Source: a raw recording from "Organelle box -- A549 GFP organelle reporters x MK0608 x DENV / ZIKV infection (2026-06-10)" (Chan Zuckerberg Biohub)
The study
Live A549 human lung adenocarcinoma cells carrying a GFP organelle marker and an mCherry virus reporter are filmed with or without dengue or Zika virus, and with MK-0608 (a chemical inhibitor of viral genome replication) or its solvent DMSO.

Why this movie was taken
It is one of nine fields of well 06, an uninfected control given 30 µM MK-0608, for comparison with uninfected DMSO and dengue-infected wells. It was not chosen for what it shows. Top left: GFP-tagged G3BP1, a stress-granule marker. Top right: label-free phase, one plane. Bottom left: mCherry pAL40, a dengue infection sensor; from general knowledge, such sensors are anchored in the endoplasmic reticulum and move into the nucleus once cut by viral protease. Bottom right: merge, GFP green, mCherry magenta. Spinning-disk confocal, 0.352 µm per pixel. Only 4 frames, at 0, 6, 12 and 18 h after the first, so cells can move, divide or detach unseen between frames. GFP is a maximum projection that may not span the cells' whole depth. Fluorescence is reduced in size, with fixed contrast and gamma 0.7; the brightest parts can saturate. Bleaching, drift and focus are uncorrected.

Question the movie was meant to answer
Without virus but with the drug, how are G3BP1 and the sensor distributed in the cells, and do these distributions or the cells change over 18 h?

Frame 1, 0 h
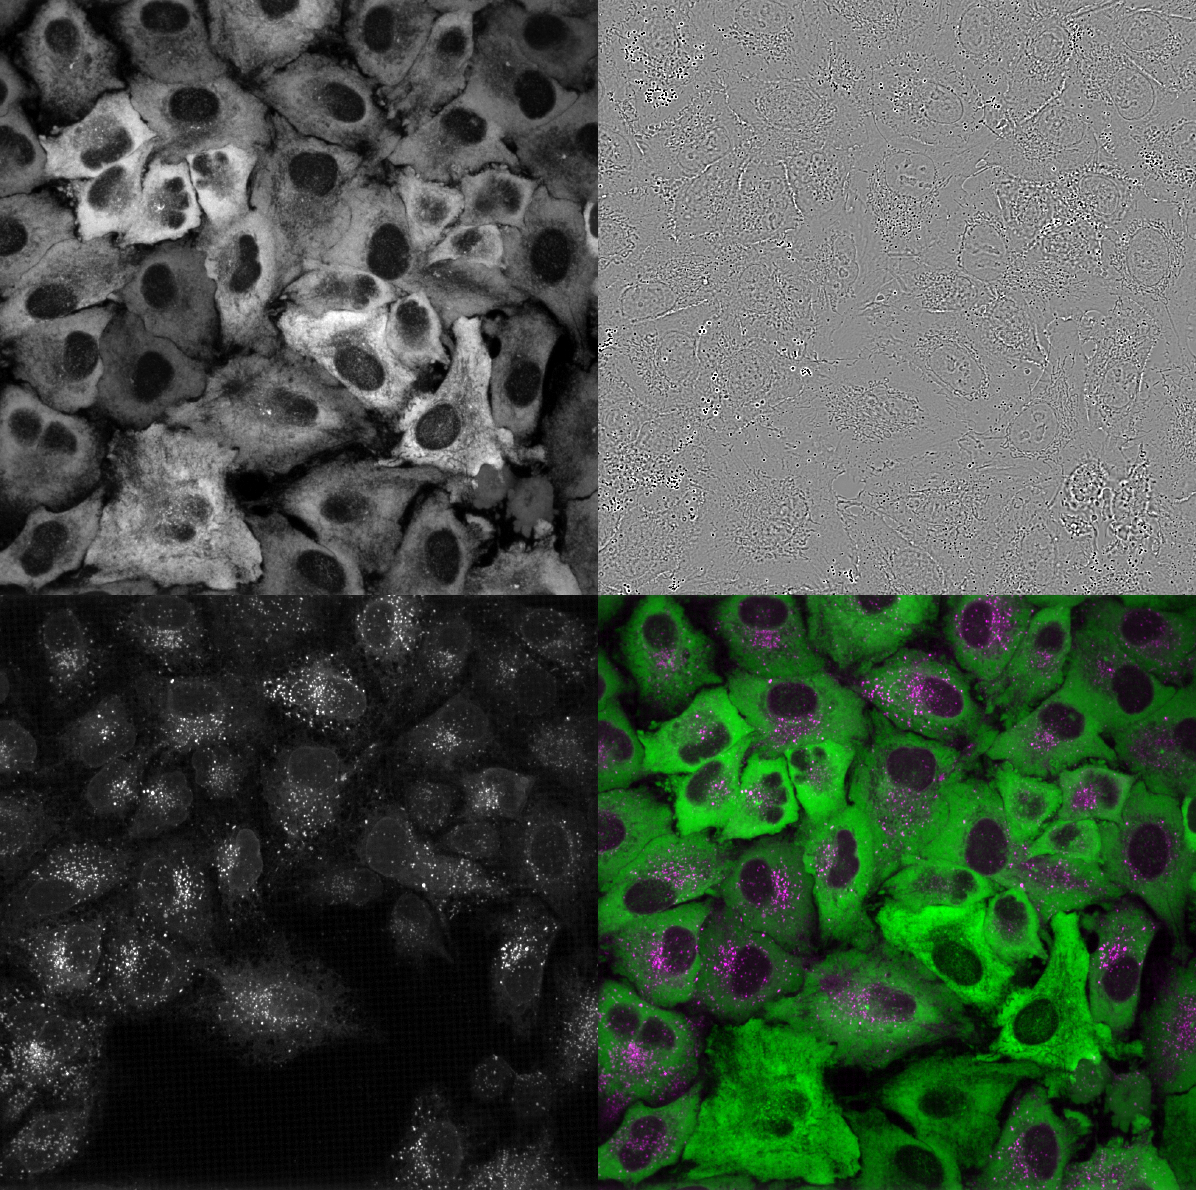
These A549 cells are an uninfected epithelial sheet in which two potential virus responses can be read at once. G3BP1 is an RNA-binding protein that normally stays dispersed in the cytosol; when stress stalls translation, it condenses with untranslated mRNA into stress granules. The pAL40 sensor is probably held on ER membrane until dengue protease cuts it and frees its mCherry to enter the nucleus. MK-0608, a nucleoside analogue, targets viral RNA synthesis, so without virus this well tests whether the drug alone disturbs either reporter or the cells.

At this first time point the cells look largely unstressed. G3BP1 fills the cytoplasm smoothly and is excluded from nuclei, its level varying severalfold between neighbours, probably through unequal expression. A few cells hold small bright specks beside the nucleus, but no cell shows the many large foci of a full stress-granule response. The sensor faintly outlines nuclei, as an ER-anchored protein should, and gathers in perinuclear puncta, possibly lysosomes digesting mCherry. No nucleus is strikingly filled, and several G3BP1-bright cells carry almost no sensor, so they cannot report cleavage. Most cells are spread and in contact; some have lobed or multiple nuclei, and two rounded, dim, blebbed cells are probably dying.

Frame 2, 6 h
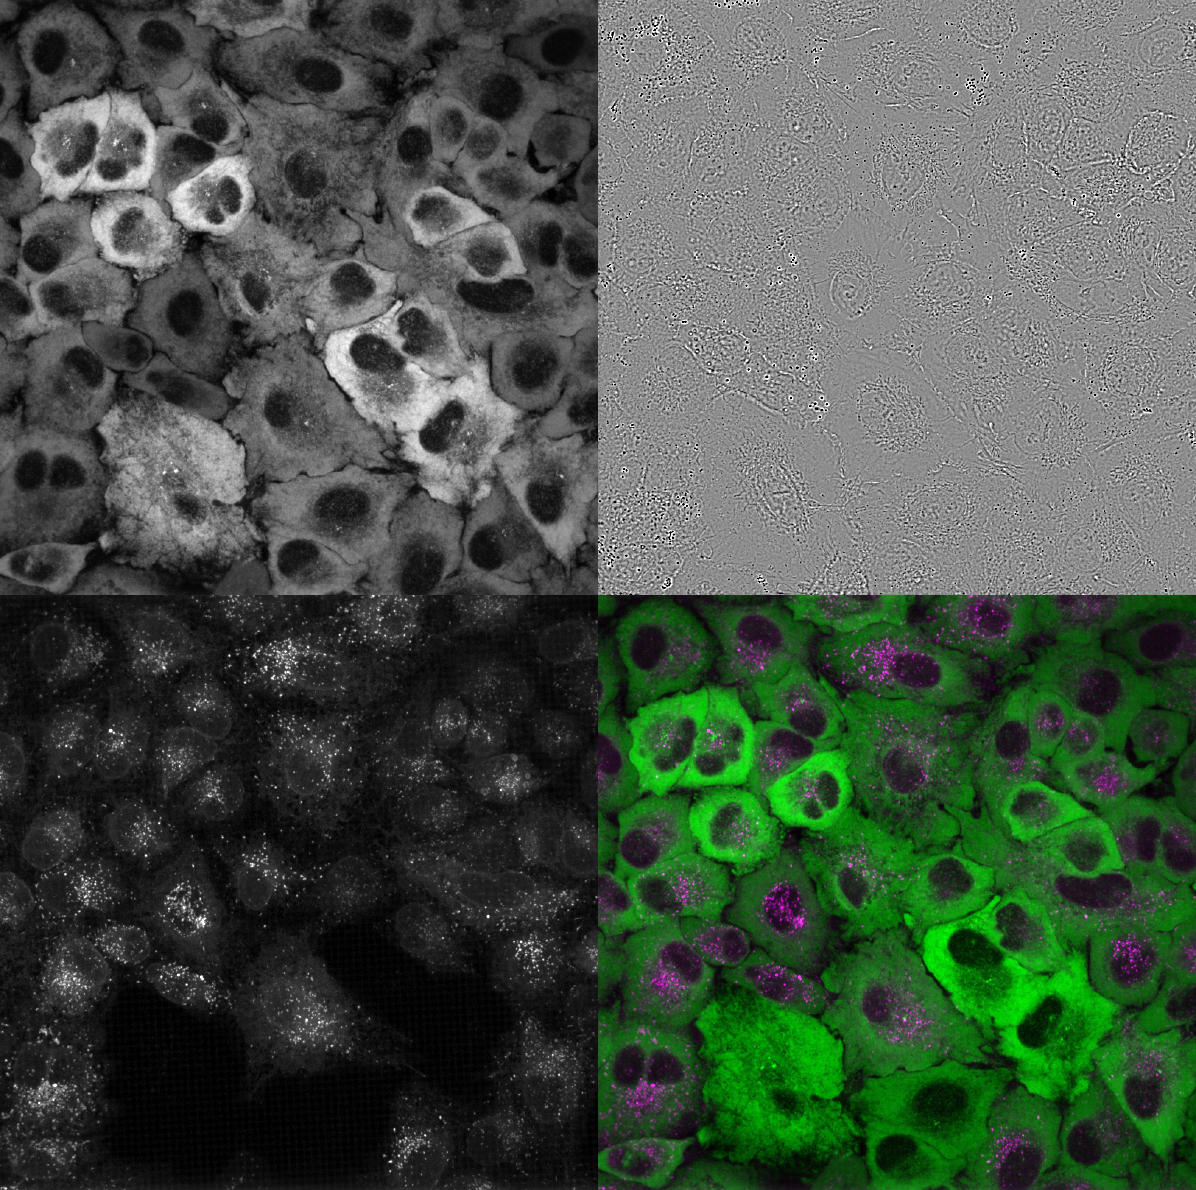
The uninfected sheet keeps remodelling without mounting a stress response. G3BP1 remains dispersed through the cytoplasm, with only a few fine specks beside nuclei, so six more hours in MK-0608 have not produced the many large condensates expected if translation stalled broadly. The sensor also stays in perinuclear puncta and faint nuclear outlines. Some puncta overlie a nucleus, but they remain discrete, probably vesicles above or below it rather than freed mCherry filling it. Several G3BP1-bright cells still lack sensor, suggesting lasting differences in expression.

Division is probably already under way. Two small, equally dim, sensor-positive cells lie beside each other near where one larger dim cell was, and another pair of small, round, touching cells sits where one broader cell spread at 0 h; both are most simply daughters of unseen divisions. Near the second pair a cell has rounded up, and G3BP1 enters its centre with no sharp nuclear edge, as expected if it is in mitosis. Other cells have moved and changed shape: one G3BP1-bright, sensor-free cell has retracted its long extension and broadened against its neighbour. The two rounded, blebbed cells are gone and living cells occupy much of their space, supporting death followed by detachment, though they may simply have drifted away.

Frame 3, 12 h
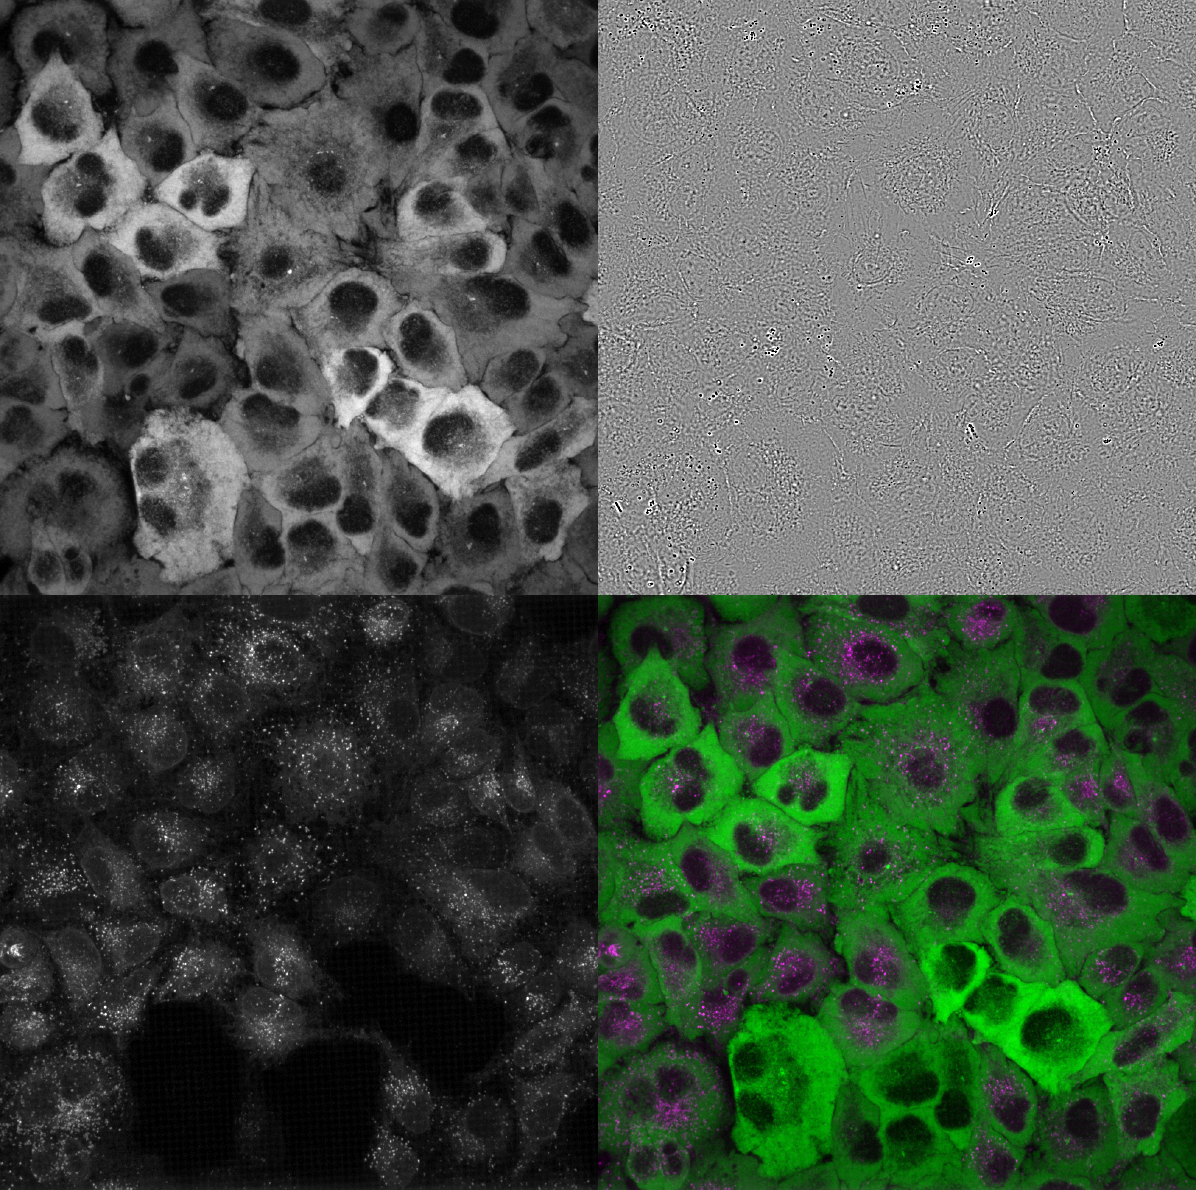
The uninfected sheet is still growing, becoming more crowded with smaller cells, now roughly 60 in the field against about 45 at 0 h, so 30 µM MK-0608 has evidently not stopped proliferation. Several places suggest unseen divisions. The broad sensor-positive cell near the centre has been replaced by two smaller ones, and a G3BP1-bright, sensor-free cell by two small bright neighbours. Below them, the pair of dimmer sensor-free cells is now at least three, as if lack of sensor were inherited by daughters, though migration could contribute. Where a cell was rounded at 6 h, a spread cell now has a nucleus in at least two pieces; if it is the same cell, its mitosis may have ended without a clean division.

The very large G3BP1-bright cell has narrowed, and two nuclei now stand out clearly. It already held two dark nuclear areas at 0 h and a fainter second one beside the obvious nucleus at 6 h, so it was probably binucleate throughout, with cytoplasm partly masking one nucleus while it was spread.

G3BP1 remains smooth and cytoplasmic, with only isolated specks, including one bright spot beside a nucleus, so translation is probably not broadly arrested. The sensor stays in perinuclear puncta and faint nuclear outlines; no nucleus fills, giving no sign of drug-induced release.

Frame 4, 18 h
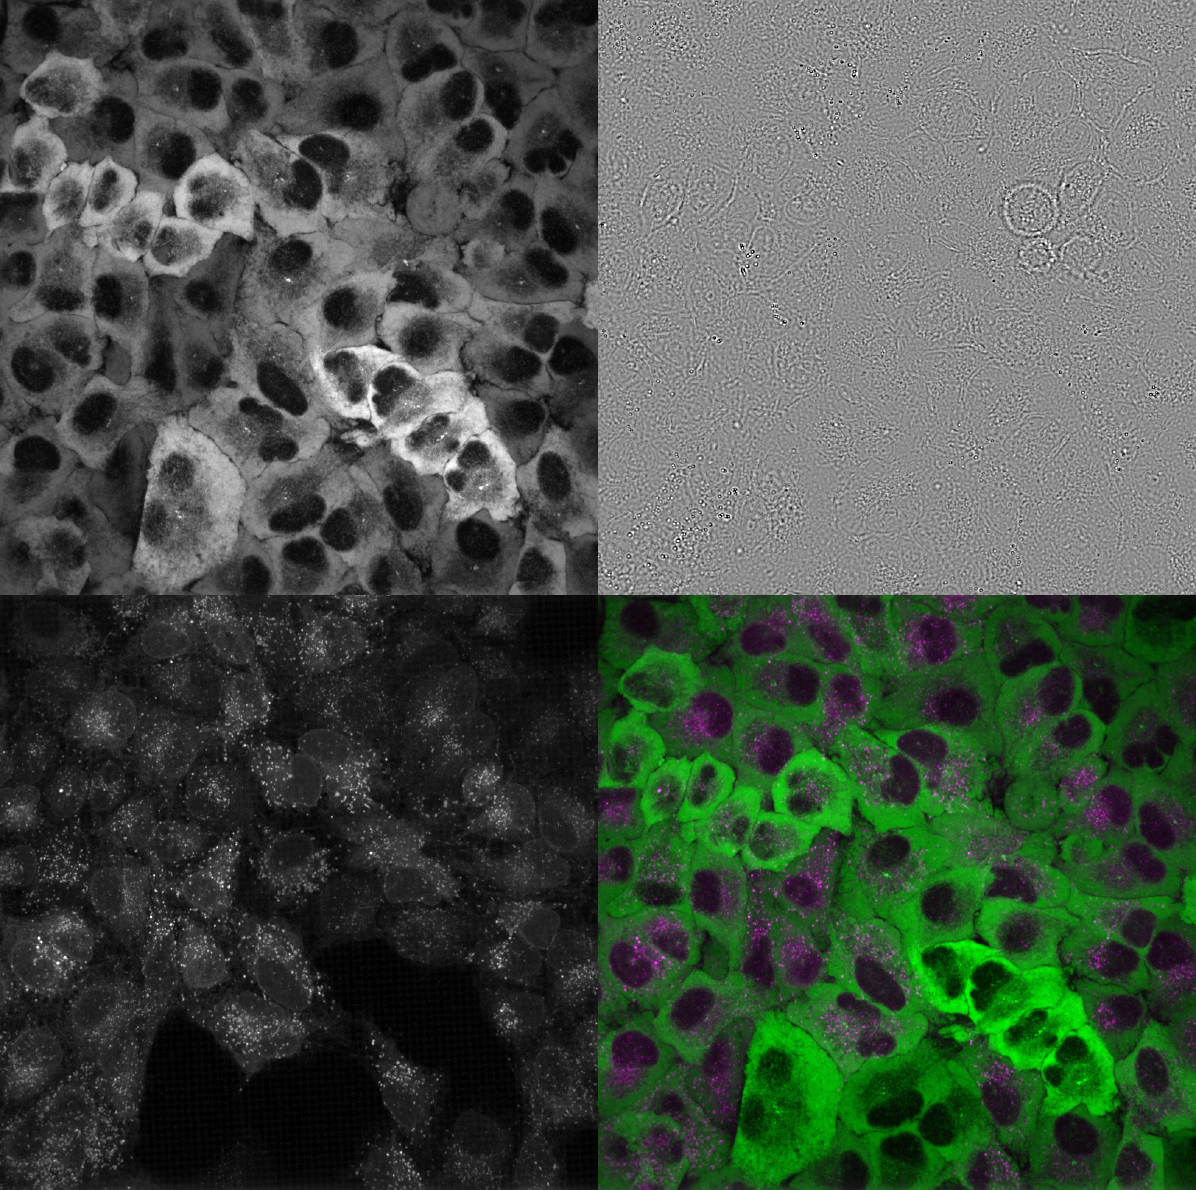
The uninfected sheet keeps proliferating and packing under MK-0608, now with roughly 70 cells in the field, about one and a half times the 0 h number. The G3BP1-bright, sensor-positive group has gone from about four cells to seven smaller ones, and two sensor-positive cells with a clear border between them lie where one broad, flat cell spread at 12 h, most simply explained by unseen divisions. The G3BP1-bright, sensor-free group has grown from three cells to four, still without sensor, as expected if lack of sensor is passed to daughters. The large binucleate cell still has both nuclei and has not divided.

Phase now shows a cluster of rounded cells. The largest, about 19 µm across and smooth-edged, has G3BP1 throughout with no dark nucleus, as in mitosis after nuclear envelope breakdown; a smaller, rough-edged neighbour looks more like a dying cell.

G3BP1 specks beside nuclei are no more numerous than at 0 h and remain few and small against smooth cytoplasm, unlike a full stress-granule response. The sensor stays in puncta and faint nuclear outlines, with no convincing nuclear accumulation, though its brightest puncta have dimmed gradually over the 18 h, probably through bleaching or focus. Over 18 h the drug alone triggers neither readout here; judging any slowing of growth needs the DMSO wells.

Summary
In these uninfected A549 cells, G3BP1 stays dispersed in the cytosol unless stalled translation drives it into stress granules, and the pAL40 sensor probably stays on ER membrane unless viral protease frees its mCherry to enter nuclei, as in a published ER-anchored reporter (PMC9640912). Neither switch was visibly thrown. At 0, 6, 12 and 18 h, G3BP1 remained smooth and cytoplasmic apart from a few small specks beside nuclei, while the sensor remained in perinuclear puncta, possibly lysosomes, and faint nuclear outlines.

The sheet itself changed. Two rounded, blebbed cells present at 0 h were gone by 6 h, probably dead and detached, and neighbours had spread into much of their space. By 6 h two pairs of small cells and a rounded cell suggested division, and by 12 and 18 h the cells were smaller and more crowded, rising from roughly 45 to 70 in the field. A cluster of rounded cells at 18 h probably includes a mitotic cell and a dying one. The cells thus kept moving and dividing in MK-0608.

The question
The movie answers this largely. All four frames show mostly diffuse, nucleus-excluded G3BP1 and a punctate, perinuclear sensor, with sensor over nuclei never clearly exceeding that around them (typical ratio 0.8 to 1.0). In a dengue-infected DMSO field, that ratio rose from about 0.8 to 8 and G3BP1 formed hundreds of foci by 18 h, so both readouts work in these cells. Uninfected DMSO fields show similar specks, puncta and rounded cells, so none needs the drug. The brightest sensor puncta dimmed gradually, but did so in DMSO too, which points to bleaching or focus rather than MK-0608.

Brief stress granules could form and dissolve within a six-hour gap, and cells without sensor could not report cleavage. Whether the drug slows growth remains open: the DMSO fields compared started more crowded, and cells cross the field edge. This movie also cannot test antiviral action.

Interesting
Sensor-free cells form a persistent patch, and their number grows between 0 and 18 h. This could be a clone that lost or silenced the transgene; similar patches occur in DMSO fields. Persistence is clear; inheritance is likely but not proven. Frequent imaging with lineage tracking, then sorting and genotyping, would test it. High G3BP1 alone does not explain it, because another G3BP1-bright group carries sensor.

Lobed or multiple nuclei recur. One very large G3BP1-bright cell probably has two nuclei throughout, partly masked at 6 h, and a cell rounded at 6 h may have become one with a nucleus in pieces at 12 and 18 h. Failed cytokinesis or A549 genome instability could explain them; a drug effect is doubtful because many are present at 0 h and also in DMSO. I am confident of the shapes, not the cause. Filming every 10 minutes with a DNA label would help.

Small G3BP1 specks sit beside several nuclei without becoming more common. They could be small stress granules, aggregates or lysosomal GFP; confidence is low. Co-staining for TIA1 and LAMP1, with cycloheximide to dissolve true granules, would separate these.

